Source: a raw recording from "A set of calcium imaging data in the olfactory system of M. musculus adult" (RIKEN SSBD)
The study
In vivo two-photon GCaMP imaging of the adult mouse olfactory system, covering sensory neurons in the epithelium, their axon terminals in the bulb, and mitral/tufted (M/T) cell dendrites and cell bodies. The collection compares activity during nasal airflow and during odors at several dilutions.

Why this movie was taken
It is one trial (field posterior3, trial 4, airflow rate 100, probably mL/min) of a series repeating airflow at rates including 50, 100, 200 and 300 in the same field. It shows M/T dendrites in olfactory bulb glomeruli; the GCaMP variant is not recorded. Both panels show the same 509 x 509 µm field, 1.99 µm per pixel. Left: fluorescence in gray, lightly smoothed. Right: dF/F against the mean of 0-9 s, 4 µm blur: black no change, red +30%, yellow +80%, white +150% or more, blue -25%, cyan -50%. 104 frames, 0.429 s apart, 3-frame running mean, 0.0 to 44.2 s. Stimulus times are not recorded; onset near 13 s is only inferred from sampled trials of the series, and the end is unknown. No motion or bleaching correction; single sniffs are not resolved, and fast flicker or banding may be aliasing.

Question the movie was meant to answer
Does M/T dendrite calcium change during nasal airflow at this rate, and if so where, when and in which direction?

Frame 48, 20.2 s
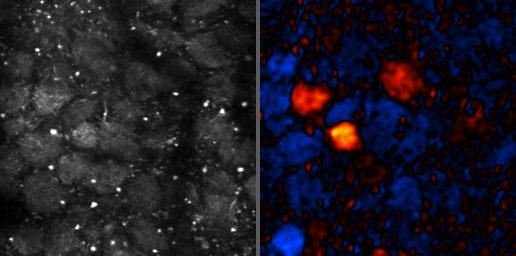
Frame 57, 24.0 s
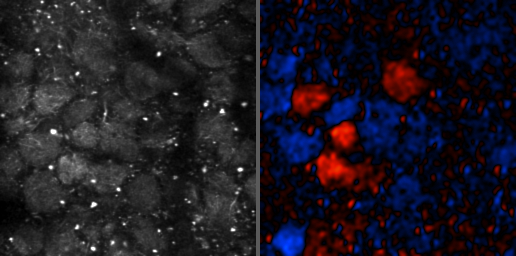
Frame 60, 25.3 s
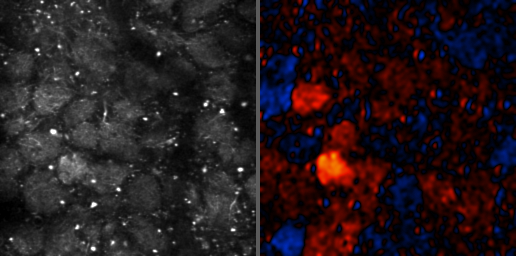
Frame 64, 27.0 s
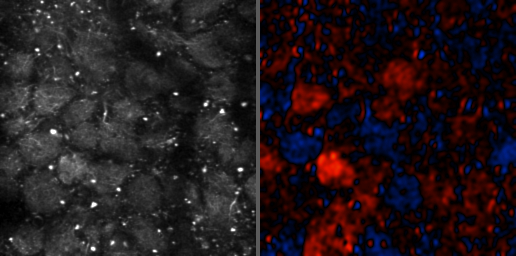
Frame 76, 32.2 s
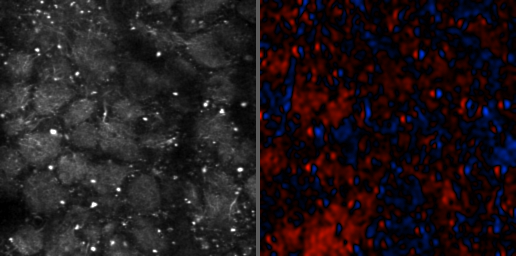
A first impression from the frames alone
One glomerulus switches on late, apparently at airflow end, after almost no response to airflow start. Seen: M/T dendrites here stay near baseline through most of the response, rise from about 23.6 s to nearly 50% by 24.9-25.3 s, and fade by about 31 s. The rise fills one glomerulus with a clear border and comes just before suppression lifts elsewhere. Notes: the same tuft switches on within about half a second in five other trials at 50, 100 and 300. Known: offset responses occur in juxtaglomerular cells. Inference: a channel-specific OFF response in bulb output, from release of inhibition, rebound firing, or sensory neurons driven by falling flow or pressure. The airflow end is inferred, so the event could instead be a delayed response to onset.

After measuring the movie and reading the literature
One glomerulus fires when nasal airflow apparently stops
In all six trials examined from one imaging field, one cluster of mouse olfactory bulb output-neuron dendrites reacted little when air began flowing through the nose but lit up strongly about ten seconds later, at the moment when activity across the rest of the field also changed, which suggests a response to the air stopping.

The test that would settle this, changing airflow duration with a recorded valve, cannot be made from these files. Everything below concerns one glomerulus in one field, seen in six trials.

Most glomeruli here rise at about 13.3 s, when airflow apparently starts. One, just below the brightest tuft, barely does: its raw bump of +0.19 to +0.30 shrinks to +0.05 to +0.15 once surrounding tissue is subtracted. That remainder is 2.3-5.2 baseline SD, so a small true ON response is likely. It then returns to baseline and fires ten seconds later, half-rising at 23.8-24.2 s in six of six trials, four at rate 100 and one each at 200 and 300. The core reaches 20-30 baseline SD, all four quadrants take part, and neighbouring puncta neither move nor defocus. The three-frame mean blurs timing by under a frame and could not create the event.

Is this the end of airflow? With this glomerulus and its surround masked, the largest abrupt change elsewhere after 19.5 s falls at 24.7 s in four of four trials at rate 100, and at 23.8 s in both higher-rate trials. At 200 and 300 two glomeruli that hold a plateau drop by half at 23.8-24.1 s. The rate-100 marker is weaker and peaks slightly after the event, so a late whole-field event locked to onset remains possible. I put an offset response at about 90%.

It is not an exclusive channel. Three other sites rise at the same step in six of six trials, at a fifth to a half of the size or slightly more (0.14-0.38 against 0.61-0.77). The bottom-left glomerulus, suppressed during flow, recovers later.

The cause is untested. The response is similar when the bright neighbour is almost silent and when it is strongly active, which argues against that neighbour alone holding it down. A dip below baseline beforehand is absent in five of six trials and slight in one; masked inhibition is still possible. A signal already present in sensory axons is equally plausible. Rate independence is suggested, not shown, with one trial at each higher rate.

The nearest paper opened, PMC13066794, shows glomerular M/T OFF responses to odours and proposes release of inhibition. Juxtaglomerular OFF responses (PMC3578271) and occasional mitral ones (PMC4219419) are also in print. Rat M/T cells were compared with clean airflow on and off, without a flow-end transient in the passages read (PMC3027679). What remains is airflow itself as the stimulus. The probable source, Iwata et al. 2017, could not be read and may already show it.

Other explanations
1. Delayed response to onset with fixed ~10.5 s latency. For: duration appears fixed; at rate 100 the blind field marker (24.7 s) peaks slightly AFTER this glomerulus half-rises (23.8-24.2 s), and the tuft has no clean fall there (steepest falls 20.4-23.8 s). Against: coincidence with the opposite-signed fall of plateau glomeruli at 200/300. A whole-bulb late event locked to onset would mimic this. ~8%.
2. Release from lateral inhibition by the bright neighbour alone. Against: neighbour at 0.6-0.8 in four rate-100 trials and 1.9-2.2 in the higher-rate trials, with similar event time and size. ~5%; correlational only.
3. Mechanism, given OFF: already in sensory axons (falling pressure, rewarming, humidity, resumed breath or residual odour). ~45%. Not tested: no axon movie of this field.
4. Mechanism, given OFF: bulb circuit release or rebound. ~45%. For: proposed for odour OFF responses (PMC13066794); possible shallow dip in 100_1. Against: 5 of 6 trials without significant dip. Not tested: no pharmacology.
5. Motion, focus, display or averaging. <1% for the event. The 3-frame mean shifts a simulated half-rise by at most 0.07 s and the 20% point by up to 0.26 s early, so it cannot create the event, but sub-frame order should not be read.
6. Spontaneous burst. 6 of 6 at one time, largest other excursion 0.06-0.12. <1%.

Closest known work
Nearest, PMC13066794 (opened): two-photon imaging of M/T glomerular dendrites; distinct glomeruli respond at odour offset; release of inhibition proposed. Same: compartment, method, glomerular OFF response. Differs: odour in awake mice, not airflow; OFF responders described as suppressed during ON, not clearly seen here. Left as new: the stimulus (nasal airflow itself) and a strong OFF response without clear prior suppression.
PMC3578271 (opened): juxtaglomerular OFF responses that follow odour offset when duration is varied, the test missing here. Differs: cell type, odour.
PMC4219419 (opened): mitral cells occasionally show odour off-responses, none in almost 1000 external tufted cell-odour pairs.
PMC6397952 (opened): M/T cells selective for odour decrements, total airflow constant.
PMC3027679 (opened): rat M/T cells with deodorized airflow on versus off, 12 of 45 air-sensitive; no flow-end transient in passages read.
PMC8059884 (opened): M/T suppression usually mirrored in glutamate input; no flow offset in passages read.
PMC13116878 (opened): airflow-driven glomerular activity; no flow-offset response in passages read.
PMC7335155, PMC5719977 (opened): nothing on flow offset in keyword passages.

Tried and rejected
Claim of a single responding glomerulus: rejected; three weaker sites also rise in 6 of 6. Claim of zero ON response: rejected; 2.3-5.2 SD remains after surround subtraction. Tuft fall as offset marker at rate 100: unusable, steepest falls 20.4-23.8 s; (78,138) likewise scattered 21.2-24.2 s; replaced by the blind tile measure. That measure also has a secondary peak at 21.7 s in 300_4 (rms z 2.41 against 3.70 at 23.8 s), and its rate-100 peaks are modest (2.1-2.7 against a median 1.1-1.3). Lateral inhibition from the bright neighbour alone: disfavoured. Region (210,12): near-zero baseline, not trusted. (99,49) and (78,138) above baseline after the event: decaying ON responses. Slow bottom rise (240,68): 0.11-0.14 at 100 but 0.01-0.02 at 200/300, so rate-dependent and not the same behaviour. The first reader's rate-50 trial was not opened.

